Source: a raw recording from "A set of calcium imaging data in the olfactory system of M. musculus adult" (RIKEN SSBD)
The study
In vivo two-photon GCaMP imaging of the adult mouse olfactory system (sensory neuron cell bodies, their axon terminals in glomeruli, and mitral/tufted cells), comparing activity during nasal airflow and during odors at several dilutions.

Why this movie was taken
It is one trial of an odor series, not chosen for what it shows. The mouse is tracheotomized, with artificial sniffing, one cycle per 0.6 s (inferred). GCaMP3 reports calcium in mitral/tufted cells, inferred to be dendrites in glomeruli. Odor: ethyl hexanoate 1:100 (from the file label) for 12 s; onset at about 55 s is inferred, not recorded. Both panels show the same 207 x 32 µm strip, 0.66 µm per pixel. Top: fluorescence. Bottom: dF/F against the 48-53 s mean (black no change, red +30%, yellow +80%, white +150% or more, blue -25%, cyan -50%), blurred by 4 µm. 263 frames, 0.106 s apart, each the mean of 3 scans, cover 48.0 to 75.8 s of an 81 s recording. Motion and bleaching are uncorrected; detector offset is not subtracted.

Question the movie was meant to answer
Does the calcium signal in this strip change around the odor exposure or with the sniff cycle, and if so where, when and in which direction?

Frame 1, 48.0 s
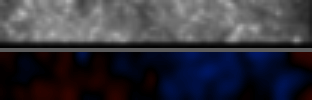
Mitral and tufted cells, the output neurons of the olfactory bulb, fill this strip with what are probably their apical dendritic tufts. In a glomerulus, those tufts receive glutamate from sensory axons that all express the same odorant receptor, while periglomerular and short-axon cells inhibit both the axon terminals and the tufts. Calcium entering during synaptic excitation and spiking brightens GCaMP3, which follows it over hundreds of milliseconds, so single 0.6 s sniffs may appear only as ripples. Airflow alone can drive some sensory neurons mechanically, so the resting bulb need not be silent. Ethyl hexanoate, a fruity ester given here at a high concentration, will test whether these dendrites are excited, inhibited or indifferent, and whether they follow the sniff.

Before the odor, the dendrites are near their resting calcium level. The labelled neuropil is textured with bright strands and spots, and a dimmer gap separates two territories of roughly glomerular width, though the borders are uncertain. One territory sits slightly above its own 48–53 s mean and most of the other slightly below. That small, opposite offset could reflect different sniff phases or spontaneous activity, but noise or slight tissue movement could also produce it, and one frame cannot decide.

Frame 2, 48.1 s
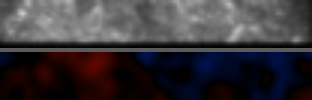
The dendrites remain at rest, with no clear response yet. The opposite offset between the two territories persists: tufts in one are still slightly above their own mean, and most of those in the other slightly below. Random detector noise would be unlikely to repeat so broadly in two independent frames, so that explanation weakens; slow spontaneous calcium, a shared sniff phase or tissue drift all remain possible.

Within the higher territory, one patch of neuropil goes from near or slightly below its mean to roughly a tenth above it. A brief burst of glutamate from sensory axons, or spontaneous mitral/tufted firing, could begin such a rise, but 0.1 s is short for GCaMP3. The strands there also change in sharpness and outline, so a small tissue movement could have brought a brighter dendrite into focus. A sniff-driven signal should return about every 0.6 s, and this interval covers only a sixth of one cycle.

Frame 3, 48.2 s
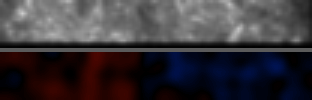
The dendrites are still at rest, and no new response has begun. The patch that rose in the last interval has already faded, leaving a weaker band through the same neuropil, while neighbouring spots in that territory have edged up. GCaMP3 usually takes hundreds of milliseconds to dim after calcium falls, so a gain that partly vanishes in 0.1 s is more likely noise or slight movement than a burst of synaptic input; my earlier suggestion of a starting calcium rise is weakened.

What holds is the difference between territories: tufts in one stay slightly above their mean and most in the other slightly below, with the switch near the dim gap. If the gap divides two glomeruli, each with its own receptor input, separate baseline drifts would be plausible. Three frames span only a third of a sniff, so a shared sniff phase or slow tissue drift cannot be excluded.

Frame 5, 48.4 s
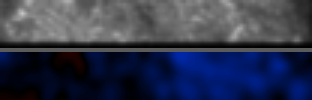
The mitral and tufted dendrites lose signal together across both territories, the first broad shift so far. Tufts in the higher territory fall from slightly above their mean to about or just below it, mostly in the first 0.1 s. Those in the other sink further, mostly in the second, to perhaps 10–15% below. The offset between territories survives on top of this shared fall, so separate baseline drifts alone, as I suggested earlier, cannot explain the signal.

A shared fall would fit the waning phase of airflow-driven input: as sensory axons release less glutamate, dendritic calcium is cleared, perhaps helped by periglomerular inhibition. About 10% in 0.2 s is plausible for GCaMP3. The bright strands and spots mostly keep their positions, arguing against a large sideways shift, but slight movement in depth with heartbeat or breathing could dim everything too. If sniffing drives it, the signal should recover and fall again about every 0.6 s.

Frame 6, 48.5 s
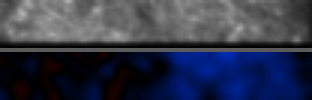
The shared fall has stopped, and the dendrites now hold near the level it reached. Tufts in the higher territory sit around their mean, with small patches a few percent above or below it that change place between frames, as noise would. Those in the other territory stay perhaps 10–15% low over nearly the same neuropil, so their dip outlasts a single frame and is unlikely to be detector noise.

If waning airflow input caused the fall, this pause could be the trough of a sniff, with calcium clearance balanced by residual input. But the territories have not clearly rebounded, and the frames still cover less than one 0.6 s cycle. Because the reference is each territory's own 48–53 s mean, the low tufts must brighten above it at some point before 53 s. Whether they do so rhythmically or by slow drift will help separate sniff coupling from spontaneous activity or movement in depth.

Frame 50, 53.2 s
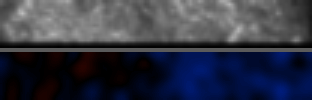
The mitral and tufted dendrites follow the sniff even without odor, weakly but regularly. Since 48.5 s, tufts in the territory that sat low have crested about every 0.6 s (48.7, 49.4, 49.9, 50.5, 51.3, 51.8 and 52.9 s, with a faint crest near 52.3 s), swinging about ±3–4% around a slower swell that lifts them to about 11% above their mean at 51.8 s and back to about 7% below by 53.2 s. The low level I had thought might be slow drift was therefore partly a trough and partly this slow swell.

Tufts across the gap share the rhythm at nearly the same phase but half the size, about ±2%, while their slow level moves the opposite way, from slightly above to slightly below their mean. A common sniff drive on top of separate slow baselines would explain both patterns. Airflow is known to entrain mitral/tufted firing without odor in rats, probably through mechanosensitive sensory neurons [PMC3027679]. Strands hardly move sideways with the sniff, which argues against lateral motion, but airflow pulsing the tissue in depth is still possible.

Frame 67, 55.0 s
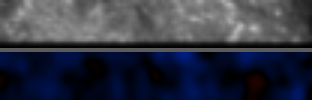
The dendrites show no odor response yet at the inferred onset. That is unsurprising even if the valve has just opened: odor must reach the nose and be drawn in, sensory neurons must transduce it through cAMP, and GCaMP3 must follow the calcium.

The small sniff ripple continues in both territories, with crests near 53.5, 54.2 and 54.8 s. In the last cycle, tufts start about 5% below their 48–53 s mean, rise to within about 2% of it at 54.7–54.8 s, then sink again by 55.0 s. The territories again move roughly together, as expected if one airflow rhythm reaches both. Tissue pulsing in depth could also do this, since strands hold their positions.

The territory that was near its mean at 53.2 s is now slightly low too. That may be only sniff phase, or a little bleaching, so it is not evidence of odor-evoked inhibition.

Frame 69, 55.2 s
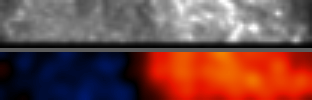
Mitral and tufted cells in one territory, the one rich in bright strands and spots, are now strongly excited, almost certainly by the first odor to reach the nose. Their dendrites go from slightly below their mean to roughly 15–25% above it within 0.1 s, then to about 30–50% above it by 55.2 s, far beyond the earlier ripple. Sensory axons responsive to ethyl hexanoate are probably releasing glutamate together. Strands and the diffuse neuropil between them brighten nearly at once, as expected if glutamate spillover and electrical coupling, known from other work, recruit sister cells within a glomerulus.

The neighbouring territory stays about 5–10% low, as before, so it shows neither excitation nor new inhibition. The response stops near the dim gap, which strengthens the idea of separate glomeruli with different receptor input. Strands hold position, so tissue movement is a poor explanation. Whether this signal follows each sniff needs further cycles.

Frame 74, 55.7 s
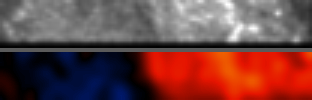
The excited mitral and tufted dendrites now behave as if each sniff delivers its own pulse of odor. Their calcium signal peaks at about 55.3 s, roughly 40–60% above the pre-odor mean, then falls to about 20–30% by 55.6 s and climbs again to about 30–40% by 55.7 s. The two rises start about 0.6 s apart, matching the sniff cycle. Sensory axons probably release less glutamate between inhalations, letting dendritic calcium clear, perhaps helped by periglomerular inhibition.

The trough stays well above rest, as expected if slow GCaMP3 decay or lingering synaptic drive carries over into the next sniff. Neuropil along the brightest strand remains strongest throughout, perhaps because its dendrites receive denser input.

The neighbouring territory stays about 2–5% low without a matching swing, so tissue pulsing explains this large rhythm poorly. The second rise is incomplete, so adaptation cannot yet be judged.

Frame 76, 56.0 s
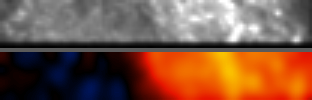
The second odor-laden sniff has driven the excited mitral and tufted dendrites at least as high as the first. Their calcium reaches about 50–60% above the pre-odor mean, and roughly 70–75% along the brightest strand, against 45–65% at the first peak. Most of the gain comes in the first 0.1 s and less in the second, so this pulse is probably near its crest. Because it began from a raised trough, the height probably reflects summation of a new calcium pulse on what was left of the last, rather than stronger glutamate release. It shows no net adaptation so far, though depression at the axon terminals could be hidden beneath that carryover.

The neighbouring tufts drift back toward their mean, with shifting patches still 5–10% low. This is no larger than their earlier ripple, so they remain essentially unresponsive. Neuropil bordering the gap edges slightly above its mean, perhaps through weak excitation there, but blurred or out-of-focus light from the bright territory is as likely.

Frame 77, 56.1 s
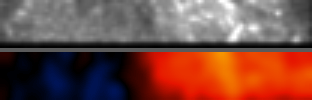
The excited mitral and tufted dendrites have passed the crest of the second sniff pulse, and their calcium signal is falling. Most of the territory drops from about 50–60% to roughly 35–45% above the pre-odor mean within 0.1 s, and the brightest strand from 70–75% to about 55–60%. This crest comes roughly 0.6–0.7 s after the first, supporting sniff-paced drive. Sensory axons are probably releasing less glutamate between inhalations, so calcium pumps and exchangers outpace entry, perhaps aided by periglomerular inhibition.

The strand remains strongest while the whole territory declines, as expected if its dendrites share one fading input. The fall is quick for GCaMP3, so slight tissue movement could add to it, although strands keep their positions. Neighbouring tufts show only shifting patches 5–10% low, no larger than their earlier ripple. Signal beside the upper gap fades with the excited territory, which fits spread light or shared weak excitation.

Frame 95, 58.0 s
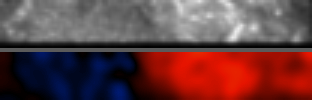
The excited mitral and tufted dendrites have settled into a steady sniff-locked rhythm, with little adaptation nearly three seconds into the response. In the latest cycle their calcium climbs from about 20% above the pre-odor mean at 57.4 s to 45–55% at 57.7–57.8 s, about 60% along the brightest strand, then returns to about 20–30% by 58.0 s. That crest falls three sniffs after the one at 56.0 s and is nearly as high, so sensory axons probably still release a strong glutamate pulse at each inhalation.

The troughs are no higher than after the first sniff. Calcium is therefore not accumulating, which weakens my suggestion that carryover was needed to explain the second peak. Clearance keeps pace with entry, perhaps helped by rhythmic periglomerular inhibition.

Neighbouring tufts hold a flat 2–4% below their mean, and their resting sniff ripple has almost vanished, from about ±2% before odor to about ±0.3%. The sniff continues, so the loss suggests that odor is weakly suppressing their ongoing airflow drive. It also makes tissue pulsing an unlikely source of their earlier ripple. In other glomeruli, suppression of mitral/tufted calcium nearly always came with reduced glutamate input [PMC8059884], so the sensory axons themselves may be quieter; lateral inhibition remains possible.

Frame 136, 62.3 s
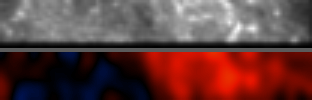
The excited mitral and tufted dendrites still follow every sniff, but seven seconds into the response they have partly adapted. Crests shrink steadily from 58 s; the one at 61.9 s reaches only about 25–35% above the pre-odor mean, just over 40% along the brightest strand, against 45–55% four seconds earlier. Calcium then falls over 0.3 s to about 10%, below the earlier troughs of 15–30%, and rebounds within 0.1 s. The cycle average has dropped by about two fifths but the sniff swing by only about a fifth, so the sustained part of the drive has faded more than the pulse. Sensory neurons probably adapt through calcium feedback on their transduction channels; after a 30 s odor, habituation of glomerular responses was traced mainly to the nose rather than the axon terminals [PMC4585128].

The response is also patchier, strongest along strands and weaker between them. Spillover-driven neuropil may have faded, but a slight focus change also fits, since strands look sharper.

Neighbouring tufts sink furthest at 58.2–58.8 s, about 6–8% below their mean, then climb back to about it by 61.8 s, still without a clear sniff swing. Weak odor-evoked suppression that fades would explain this; bleaching alone would not reverse.

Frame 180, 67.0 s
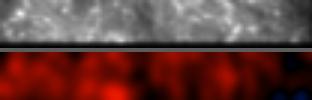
Ethyl hexanoate still drives the responding mitral and tufted dendrites on each sniff almost 12 s into the exposure, and adaptation has not deepened. Crests recover slightly, from about 30% at 61.9 s to 35–38% through 63–65.5 s. In the latest cycle calcium rises from about 15% above the pre-odor mean at 66.5 s to 30–40% at 66.7–66.8 s, about 50% along the brightest strand, then falls to about 10% by 67.0 s. The early adaptation has therefore levelled off. The fall is an ordinary trough so far, not evidence that the odor has ended.

The neighbouring tufts have changed more. Their calcium creeps up from about their mean at 62 s to 6–9% above it by 66 s, with a brief bump to 14% at 65.3 s. It then steps from 11% to 17% between 66.9 and 67.0 s as the responding territory falls, with one patch near 30%. The earlier suppression may be wearing off or giving way to weak excitation. A slow focus change could add to the gradual creep, since their spots sharpen, but drift poorly explains the sudden step.

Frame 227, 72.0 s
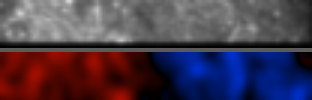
The neighbouring mitral and tufted dendrites, silent during the odor, are the ones excited when it ends. Their calcium climbs from about 17% above the pre-odor mean at 67.0 s to 36% at 67.5 s, with patches near 50%, holds at about 25–32% until 68.7 s, then halves over roughly 3 s to 8–17% by 72 s. The rise fills their whole territory and stops at the gap, and their sniff ripple returns at about ±3%, larger than before odor. This is an offset response. Rare offset-excited neurons and glomeruli are known in mouse bulb [PMC3578271], and some mitral/tufted cells signal a drop in concentration [PMC6397952]. Ongoing airflow drive, weakly suppressed early in the odor, probably rebounds, either in the sensory axons or because lateral inhibition lifts. Direct late excitation by lingering odor is not excluded.

The formerly excited dendrites lose their large sniff pulses: only a remnant of about 4% marks the next sniff at 67.3 s. They pass baseline at about 67.4 s, reach 13% below it by 68.3 s, and then average about 10% below, with a small ripple. Adapted sensory axons or lingering inhibition could hold calcium low. Opposite changes in the two territories rule out uniform bleaching. A sideways creep of about 1 µm cannot account for a rise across a whole territory; focus may add a little.

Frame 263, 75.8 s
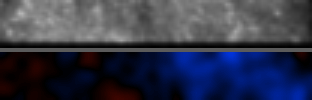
The dendrites excited at odor offset settle back toward rest, while those that answered ethyl hexanoate stay below it. Calcium in the offset-excited tufts averages about 11% above the pre-odor mean from 72 to 74 s, still cresting at 18% near 73.4 s, then about 5%, and reaches their mean at 75.8 s. Such a decay over seconds fits an excitation wearing off, as rebounding sensory axons or relieved inhibition return to balance.

The formerly odor-excited dendrites move between about 6% and 15% below their pre-odor mean and show no net recovery. Single troughs reached 10% below before odor, but never as a level held for many sniffs, so this is a sustained post-odor depression. Adapted sensory axons, lingering inhibition or reduced intrinsic excitability could cause it; focus or local bleaching may contribute.

Both territories keep a small sniff rhythm of about ±2–3%, nearly in phase. In the offset-excited tufts it is larger than before odor, and in the others smaller. Airflow therefore still seems to pace both, with the balance between the two glomeruli reversed.

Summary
In each glomerulus, sensory axons sharing one odorant receptor excite mitral and tufted dendrites, while local interneurons restrain both; GCaMP3 reports the resulting dendritic calcium. From 48 to 55 s both territories stayed near rest, with a small ripple at the sniff rate (±3–4% in one, ±2% in the other). At about 55.1 s, dendrites in one territory became strongly excited, averaging 47% above rest by 55.3 s, and then pulsed with every sniff, probably because each inhalation delivered fresh glutamate and clearance followed. Crests near 50% until 57.8 s sank to about 30% by 61.9 s, then held at 33–38%. Across the dim gap, the neighbouring dendrites instead sat 2–8% low early in the odor, lost their ripple, and crept up later. When the odor ended the roles reversed: by 67.5 s the neighbours rose to 36% above rest and decayed over about 8 s, while the first territory fell to about 10% below rest and stayed there until 75.8 s.

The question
Yes, the calcium signal changes with both odor and sniff, differently in the two territories. One is excited from about 55.1 to 67 s, with 20 sniff-paced crests (first at 55.3, last at 66.7 s). Its neighbour is weakly suppressed at first and excited at offset (67.0–67.5 s), then declines. The first territory's post-odor depression averages 10% for over 7 s, longer than any baseline dip. Resting sniff coupling is present in both, nearly in phase. Tissue movement is unlikely to produce all of it, because the neighbour's ripple shrank to under ±0.5% during the early odor and returned at about ±3% afterwards although the sniff continued. Three other trials of the same odor show the same sequence. Odor timing is inferred, no blank-air trial was available, and movement in depth was not measured directly.

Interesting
1. The neighbour glomerulus responds to odor offset. Confident in the event, since all four trials show it, peaking at 36–44%; unsure of the cause. Its early suppression and lost ripple suggest that the odor reduces its ongoing airflow drive, which then rebounds. Mitral/tufted suppression usually accompanies reduced glutamate input [PMC8059884], favouring the sensory axons; relief from lateral inhibition by the excited glomerulus is the alternative. Imaging sensory axon terminals in the same strip, with varied odor durations, would separate them.

2. Adaptation was early and incomplete. Between 56–58 s and 61–63 s the cycle average fell by about two fifths but the sniff swing by only about a fifth, so sustained drive fades more than phasic drive. Fairly sure of the pattern; terminal imaging would show whether the loss is presynaptic.

3. One bright strand repeatedly carried the largest fractional rise (55.7 s). Its dendrites may receive denser sensory input, or simply contain less background light. Moderately sure of the pattern, unsure of the cause; sparse labelling with glutamate imaging could separate these.

